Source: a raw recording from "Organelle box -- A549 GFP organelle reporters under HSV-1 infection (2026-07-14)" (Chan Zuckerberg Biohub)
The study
Live human lung adenocarcinoma cells (A549), each well carrying one GFP-tagged organelle marker, are left uninfected or given mCherry-tagged herpes simplex virus 1 (HSV-1) at MOI 3 and imaged on a spinning-disk confocal.

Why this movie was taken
It is one field of many in a survey of organelle markers during infection, not chosen for what it shows. This is infected well C2; uninfected fields (wells A2, B2) are the controls. Top left: GFP marker, labelled EDC4 (P-bodies), but the name is doubtful: its pattern matches ATG101 (autophagosome formation sites) on other plates, so lines may have been swapped. Top right: label-free phase, one plane. Bottom left: viral mCherry, which fills infected cells, one plane. Bottom right: Hoechst (DNA), one plane. Seven frames, at 0, 3, 6, 9, 12, 15 and 18 h after virus addition; 0.351 µm per pixel. GFP is a maximum projection that may not span the cells' whole depth. Fluorescence is reduced in size, with gamma 0.7 and fixed contrast; the brightest parts can saturate. Bleaching, drift and focus are uncorrected. Cells can move, divide or detach unseen between frames.

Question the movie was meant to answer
Do the GFP pattern, cell shape, mCherry signal and nuclear DNA stain change over 18 h after virus is added, and if so, when and in which cells?

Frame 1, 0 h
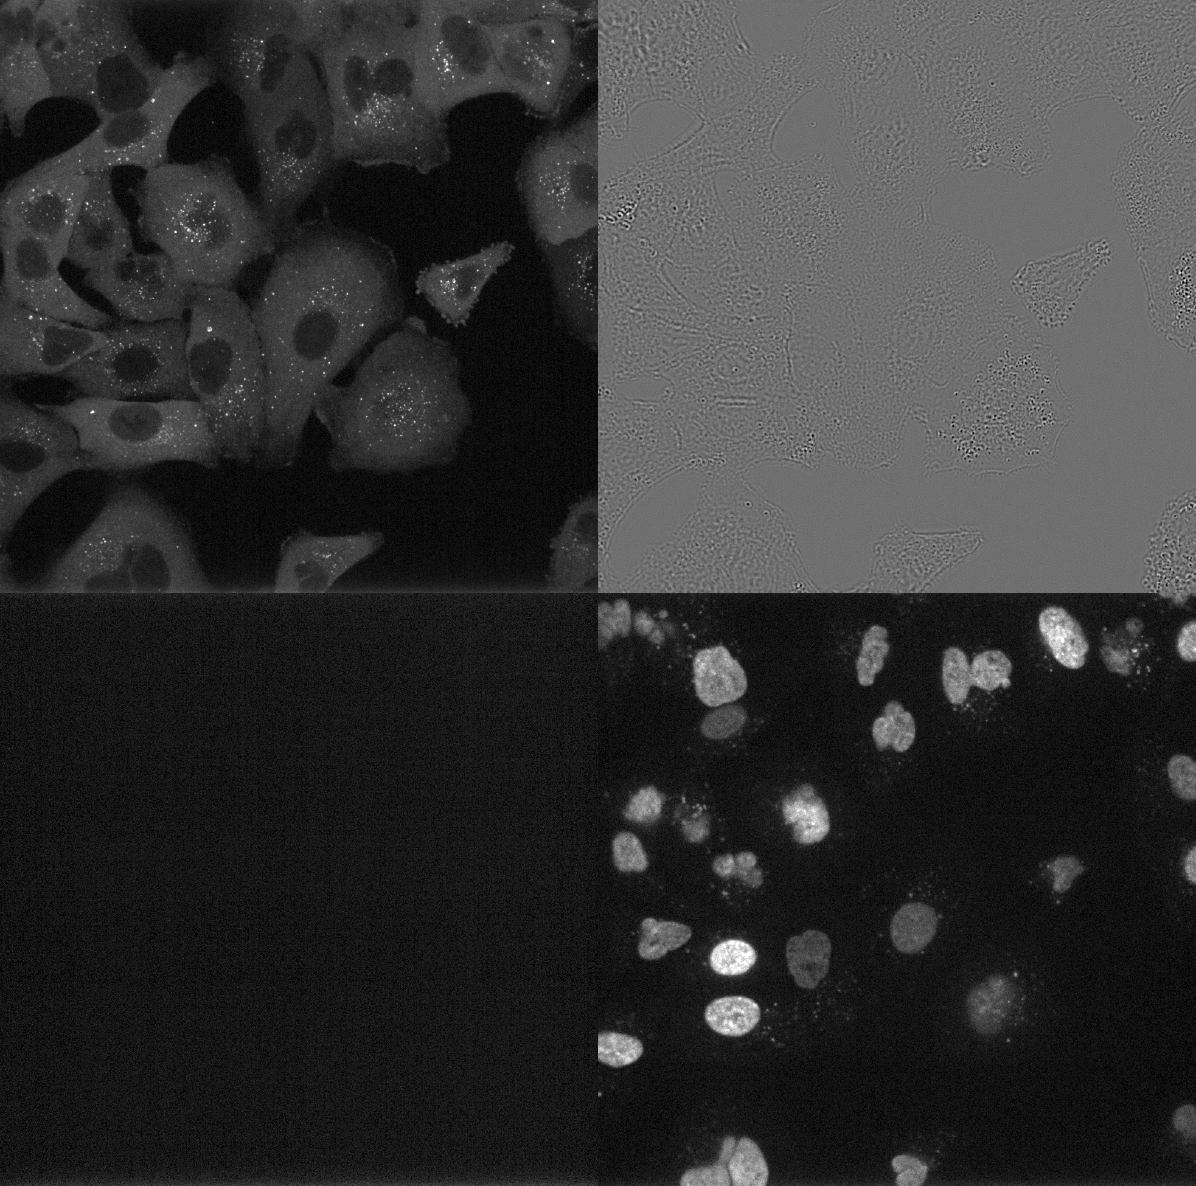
These A549 cells form a patchy epithelial sheet at the moment HSV-1 is added, and they give a baseline before viral gene expression. From other work, HSV-1 capsids travel to nuclear pores and release their DNA into the nucleus. There, immediate-early, early and late genes switch on in turn, and growing replication compartments push host chromatin toward the nuclear rim. No cell has detectable mCherry yet, as expected if the reporter must first be made from viral genomes.

The GFP-tagged protein is mostly diffuse in the cytosol and largely excluded from nuclei, with a minority gathered into puncta, often clustered beside the nucleus. If the marker is EDC4, these are P-bodies, sites of mRNA decapping and storage; if it is ATG101, they are autophagosome-initiation sites. HSV-1 acts on both pathways, degrading mRNA through vhs and restraining autophagy through ICP34.5, but this frame cannot settle the identity.

Most cells are flat and well spread, though one small, isolated cell has a ragged, blebby edge. Several nuclei are already lobed or fragmented-looking, and Hoechst intensity varies widely, so neither feature alone can later be taken as infection. The faint Hoechst specks outside nuclei are possibly dye in lysosomes or mitochondrial DNA.

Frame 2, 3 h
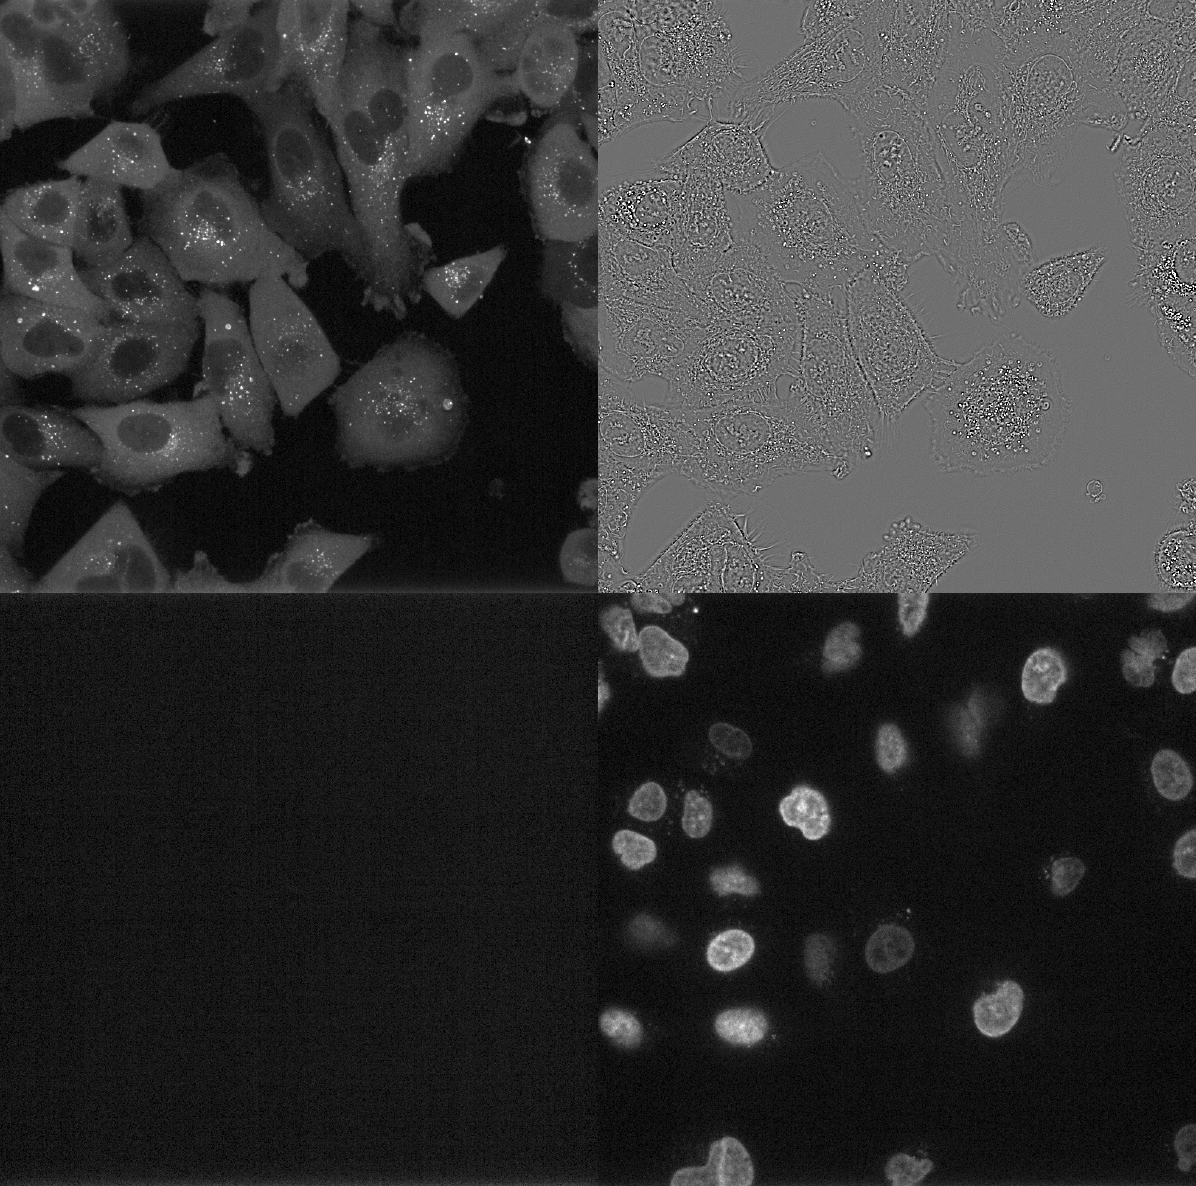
The cells are still moving and reshaping, with no sign of viral gene expression: mCherry stays at background everywhere. That fits the first hours after entry, when incoming genomes may be active but too little reporter has been made and matured, so this frame cannot say which cells are infected.

The broad cell at the centre of the sheet has drawn in to a compact, angular shape, while cells above it have stretched and pushed ragged protrusions into the gap. Ordinary A549 motility could explain this. The small isolated cell has lost most of its blebs, so it was probably not dying.

GFP puncta persist and still cluster beside nuclei in many cells, with no shared gain or loss.

Many nuclei now show a sharper Hoechst rim and dark, nucleolus-like holes. This could resemble early chromatin margination, but sharper phase detail suggests a different focal plane. Several formerly lobed nuclei look smoother, so their fragmented look at 0 h was probably partly due to focus.

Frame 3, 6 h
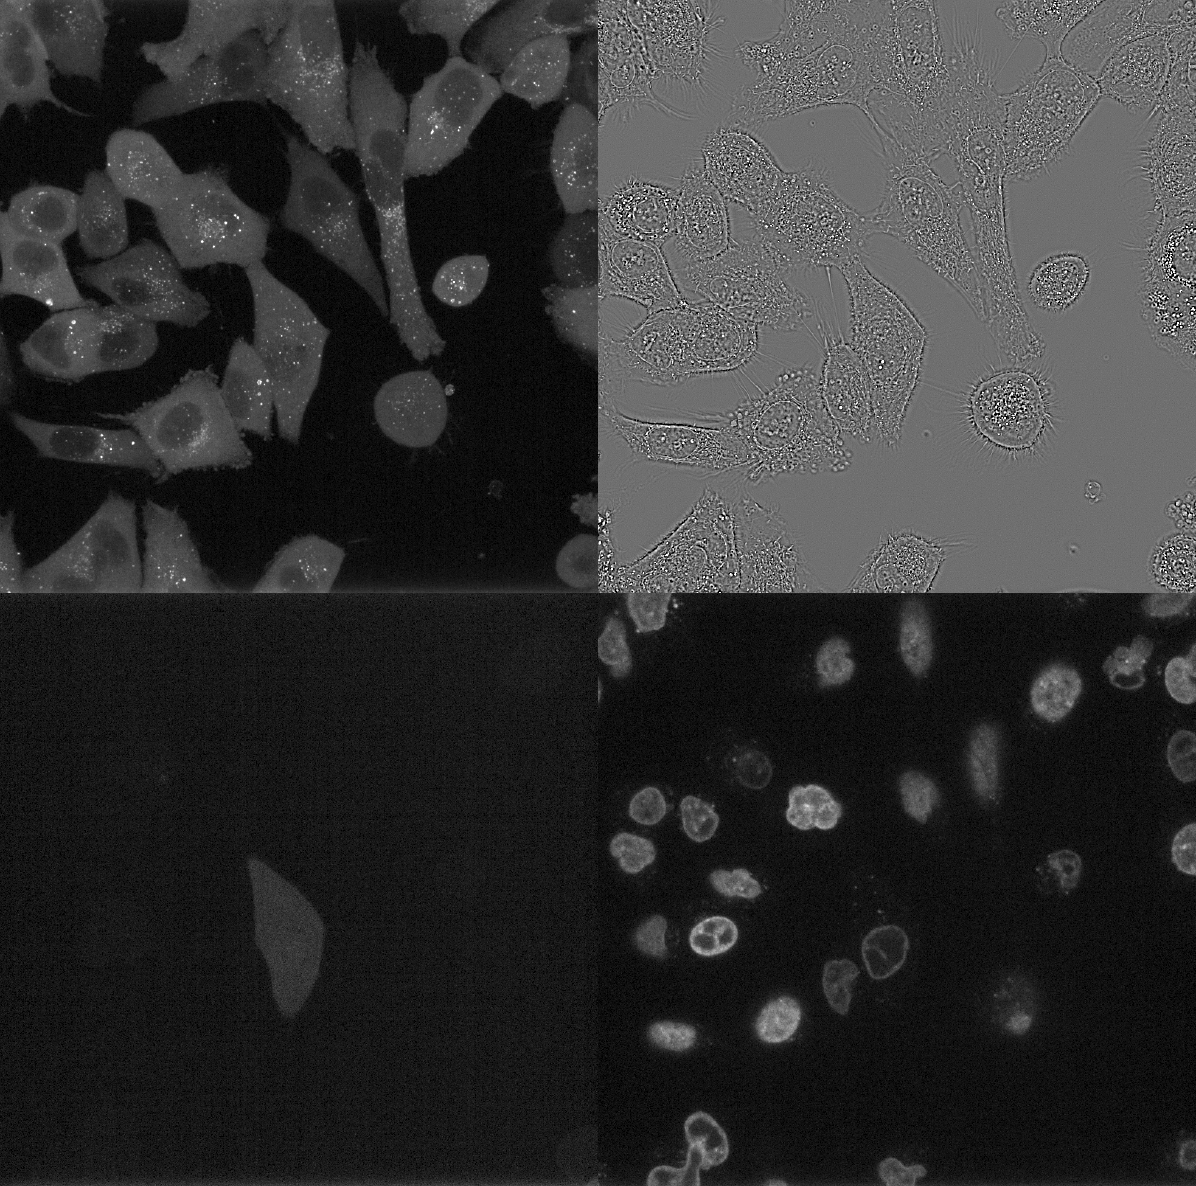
HSV-1 gene expression has become detectable, clearly in one cell and barely in about six others. mCherry evenly fills the angular cell at the centre of the sheet. Its nucleus has changed too, with Hoechst confined to a thin rim and one internal strand around a large, dark interior. Replication compartments have probably expanded and pushed host chromatin outward, as seen in other cell types (PMC6832731).

A bright oval nucleus to its left has opened large voids between chromatin strands, and one near the lower edge has hollowed. Both cells carry faint mCherry, less than a tenth of the central cell's level, so chromatin change and reporter appear within the same 3 h interval. Uninfected nuclei at this hour keep filled, textured interiors, which makes a focus or nucleolar effect unlikely here. The small, once-blebby isolated cell is also faintly positive.

The large, isolated spread cell has rounded up, leaving retraction fibres, and many puncta are no longer visible. Infection, mitotic entry or stress could explain this; its nucleus is too poorly focused to tell. Other cells have also retracted: cells cover about 47% of the field, down from 59% at 3 h, whereas uninfected cells spread over the same hours. GFP puncta persist in most cells, including the mCherry-positive one, so there is no shared marker response yet.

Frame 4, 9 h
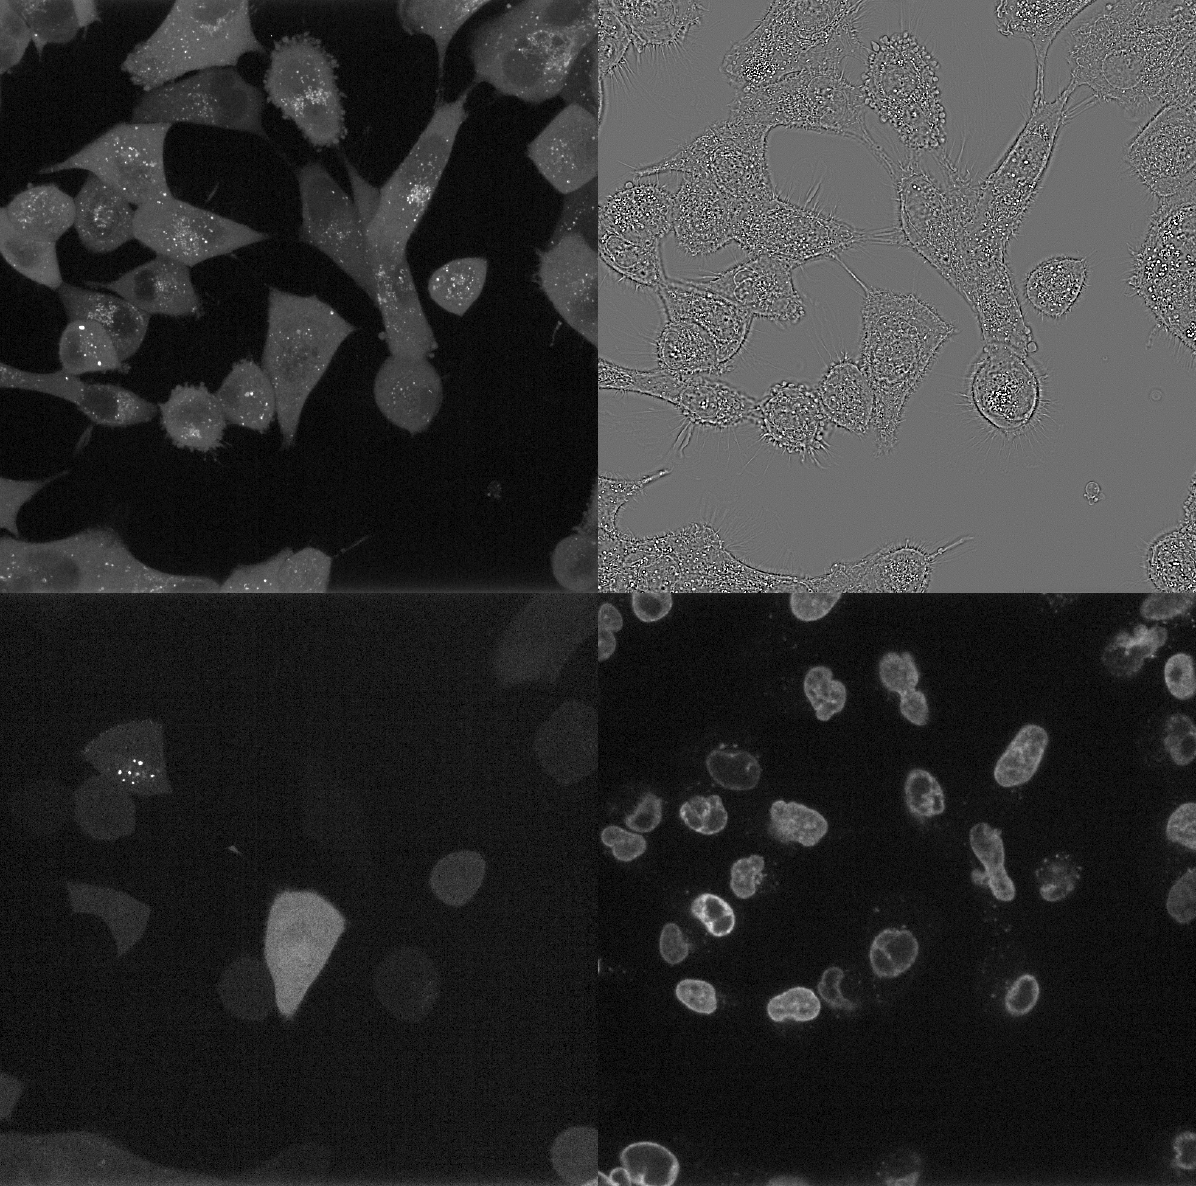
HSV-1 gene expression is spreading through the sheet asynchronously: the central cell is about four times richer in mCherry, and about fourteen others are now positive, several of which were barely detectable at 6 h. This probably reflects unequal genome doses or start times, since one replication cycle offers little time for secondary spread; onsets differing by more than 3 h occur in other HSV-1-infected cells at MOI 5 (PMC5671993).

The cells with the void-filled oval nucleus and the hollow lower-edge nucleus have risen about tenfold in mCherry. One upper-left cell carries intense mCherry spots inside the rim of its hollowed nucleus, probably intranuclear reporter accumulations. At the lower edge, two cells that had a clear gap between them at 6 h now share continuous cytoplasm and graded mCherry without a boundary. Virus-driven fusion is likely, though overlap at the field edge is possible.

The rounded cell remains rounded and is weakly positive; its intact, ring-like interphase nucleus argues against mitosis and makes infection likely. However, two newly contracted, blebby cells lack clear mCherry, so shape alone does not identify infection.

GFP puncta persist in positive and negative cells alike, but one large positive cell at the sheet's edge has a winding GFP network beside its nucleus, the first distinct change in the marker.

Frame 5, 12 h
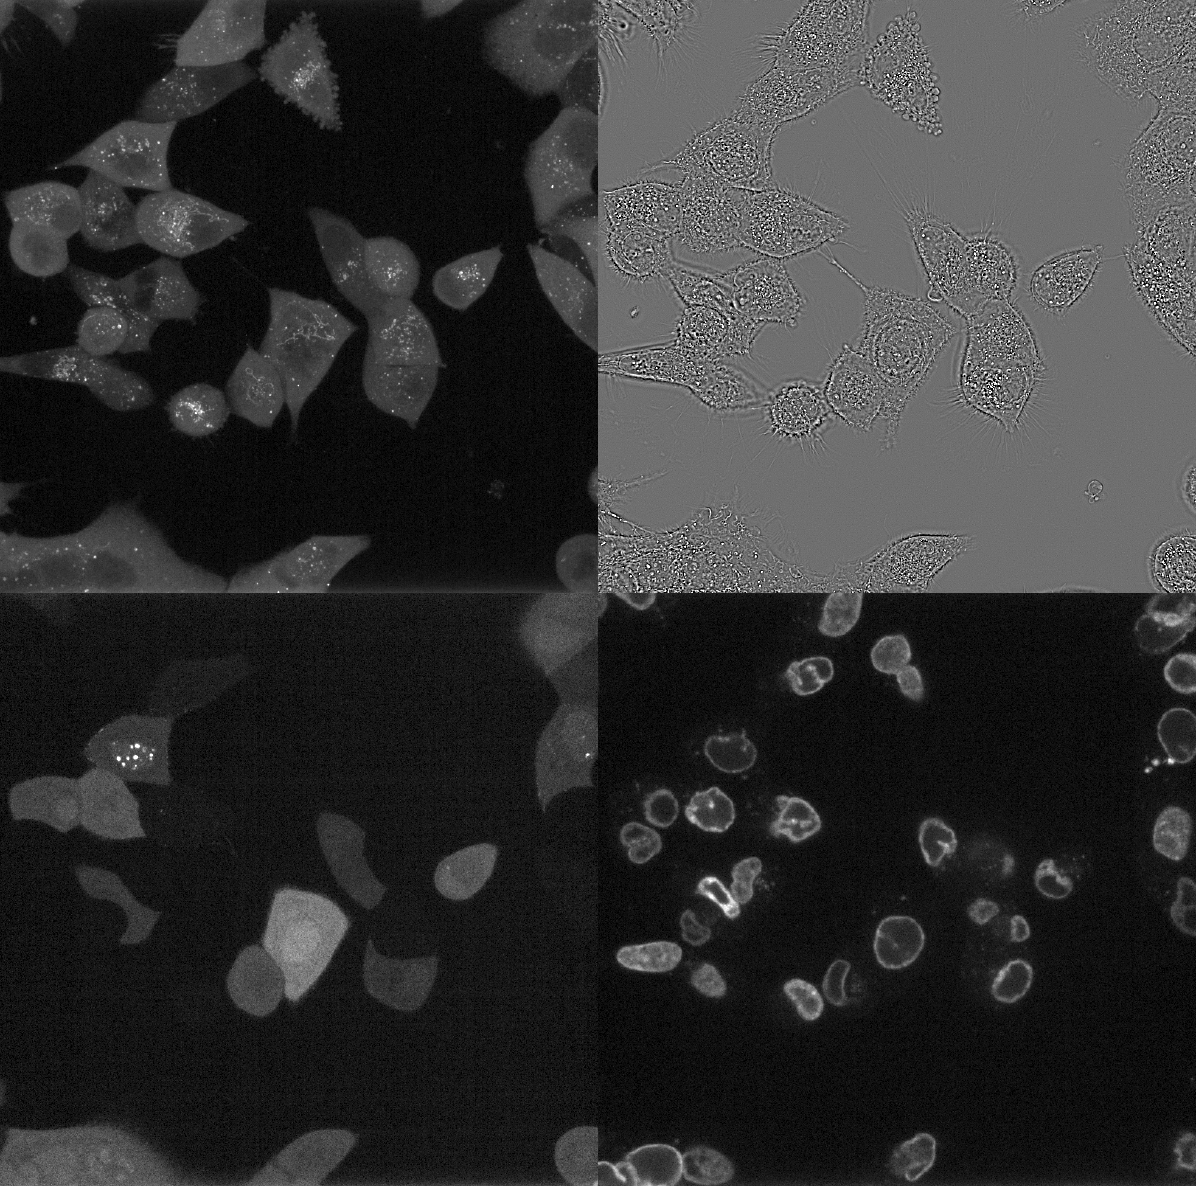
HSV-1 gene expression has strengthened in most positive cells and now registers at about 20 of 28 nuclei, though clear negatives remain. The central cell's nucleus is round with a thin Hoechst rim and little internal strand, consistent with replication compartments filling it. Two upper-left nuclei changed from textured to rimmed and void-filled as their cells first became faintly mCherry-positive, so chromatin reorganises at about the time reporter appears. In the spotted cell, the mCherry spots stayed within the nucleus and became more numerous, favouring intranuclear accumulations.

The GFP marker now changes in several infected cells: the central cell, its positive neighbour and a faintly positive oval cell of the upper-left cluster carry winding strands or loops beside the nucleus, where they had puncta at 9 h. Uninfected cells at this hour have puncta only, so strands are probably a response to infection. They could be GFP-tagged protein on remodelled membranes or aligned puncta.

The rounded positive cell has respread, so its rounding was reversible. A long mCherry-negative neighbour has rounded up, while a blebby, previously negative cell has become compact with crowded puncta and faint mCherry, so contraction can come before or with the reporter.

At the lower edge, a still-textured nucleus lies in brightly positive cytoplasm beside hollow ones, as expected if fusion brought it in recently.

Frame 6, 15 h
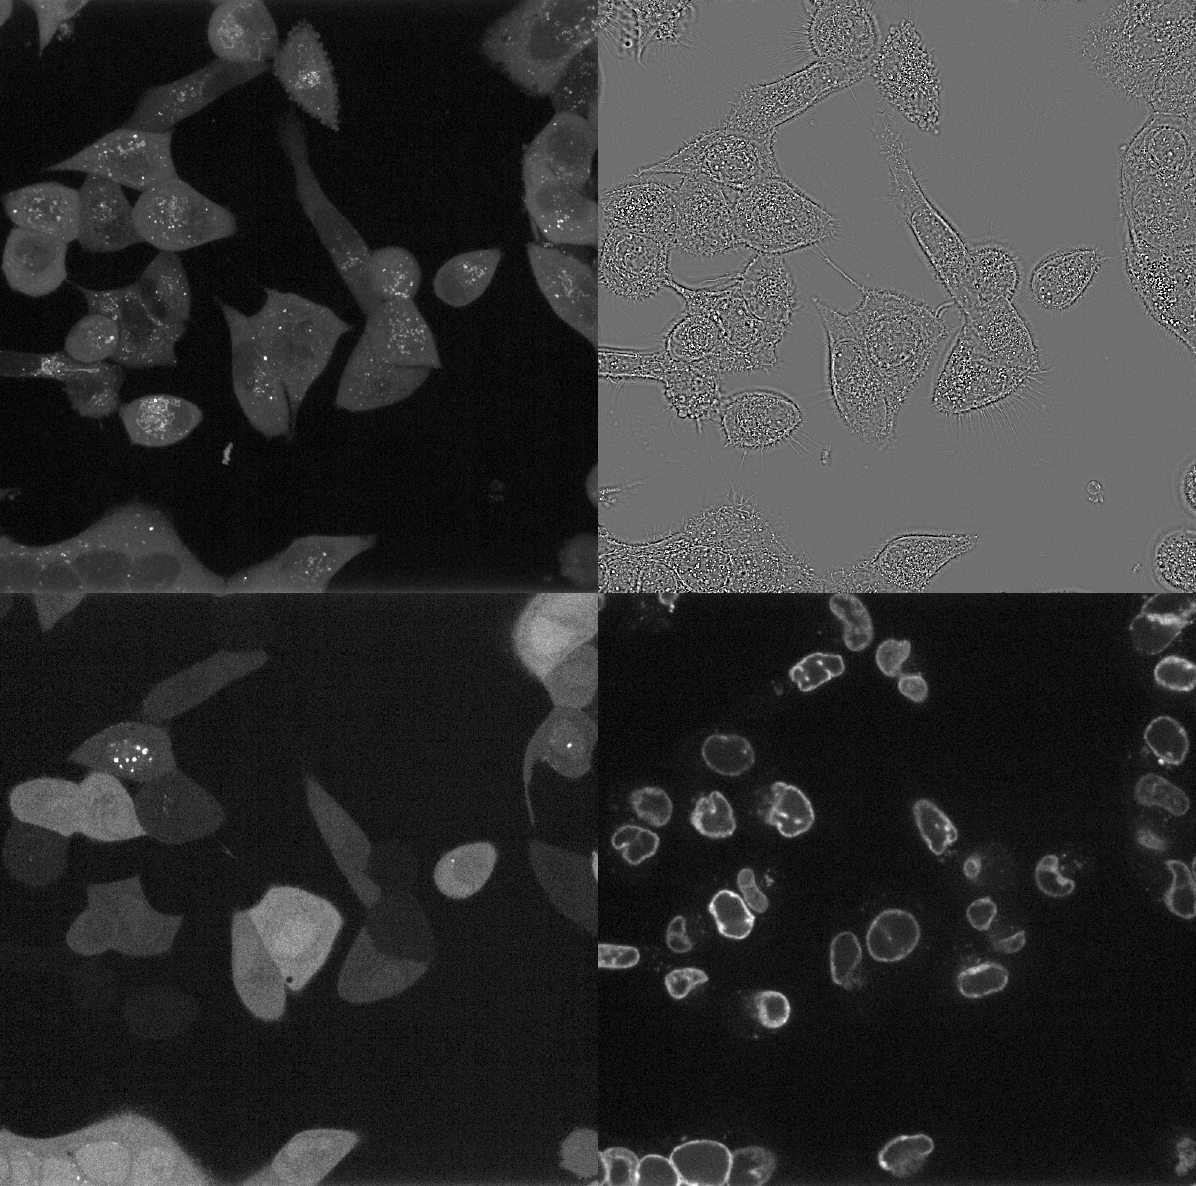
HSV-1 gene expression is still recruiting cells and now registers at about 25 of 28 nuclei. The oval cell at the right end of the upper-left cluster, barely positive at 12 h, is about four times brighter. The contracted cell with crowded puncta has respread and brightened as its textured nucleus hollowed out, so its contraction may have been an early infection response. A rounded cell at the top is faintly positive while its nucleus is still lobed and textured, so reporter can also come before hollowing. The blebby cell beside it remains negative with evenly textured chromatin, so contraction alone is still not diagnostic. Infected cells stay motile: one positive cell has extended a long process upward.

GFP strands come and go cell by cell. The central cell has lost its strands and most puncta, leaving diffuse signal, while its neighbour and the oval cell have returned mainly to puncta. New strands have formed in the respread cell, the rounded top cell and two other positive cells. All these cells are mCherry-positive, which supports a transient response that follows each cell's own infection clock.

Several nuclei now crowd the lower-edge cytoplasm without mCherry boundaries between them, and the formerly textured one has begun to open voids. This strengthens the case for virus-driven fusion, although pre-existing multinucleation contributed, since paired nuclei were there at the start.

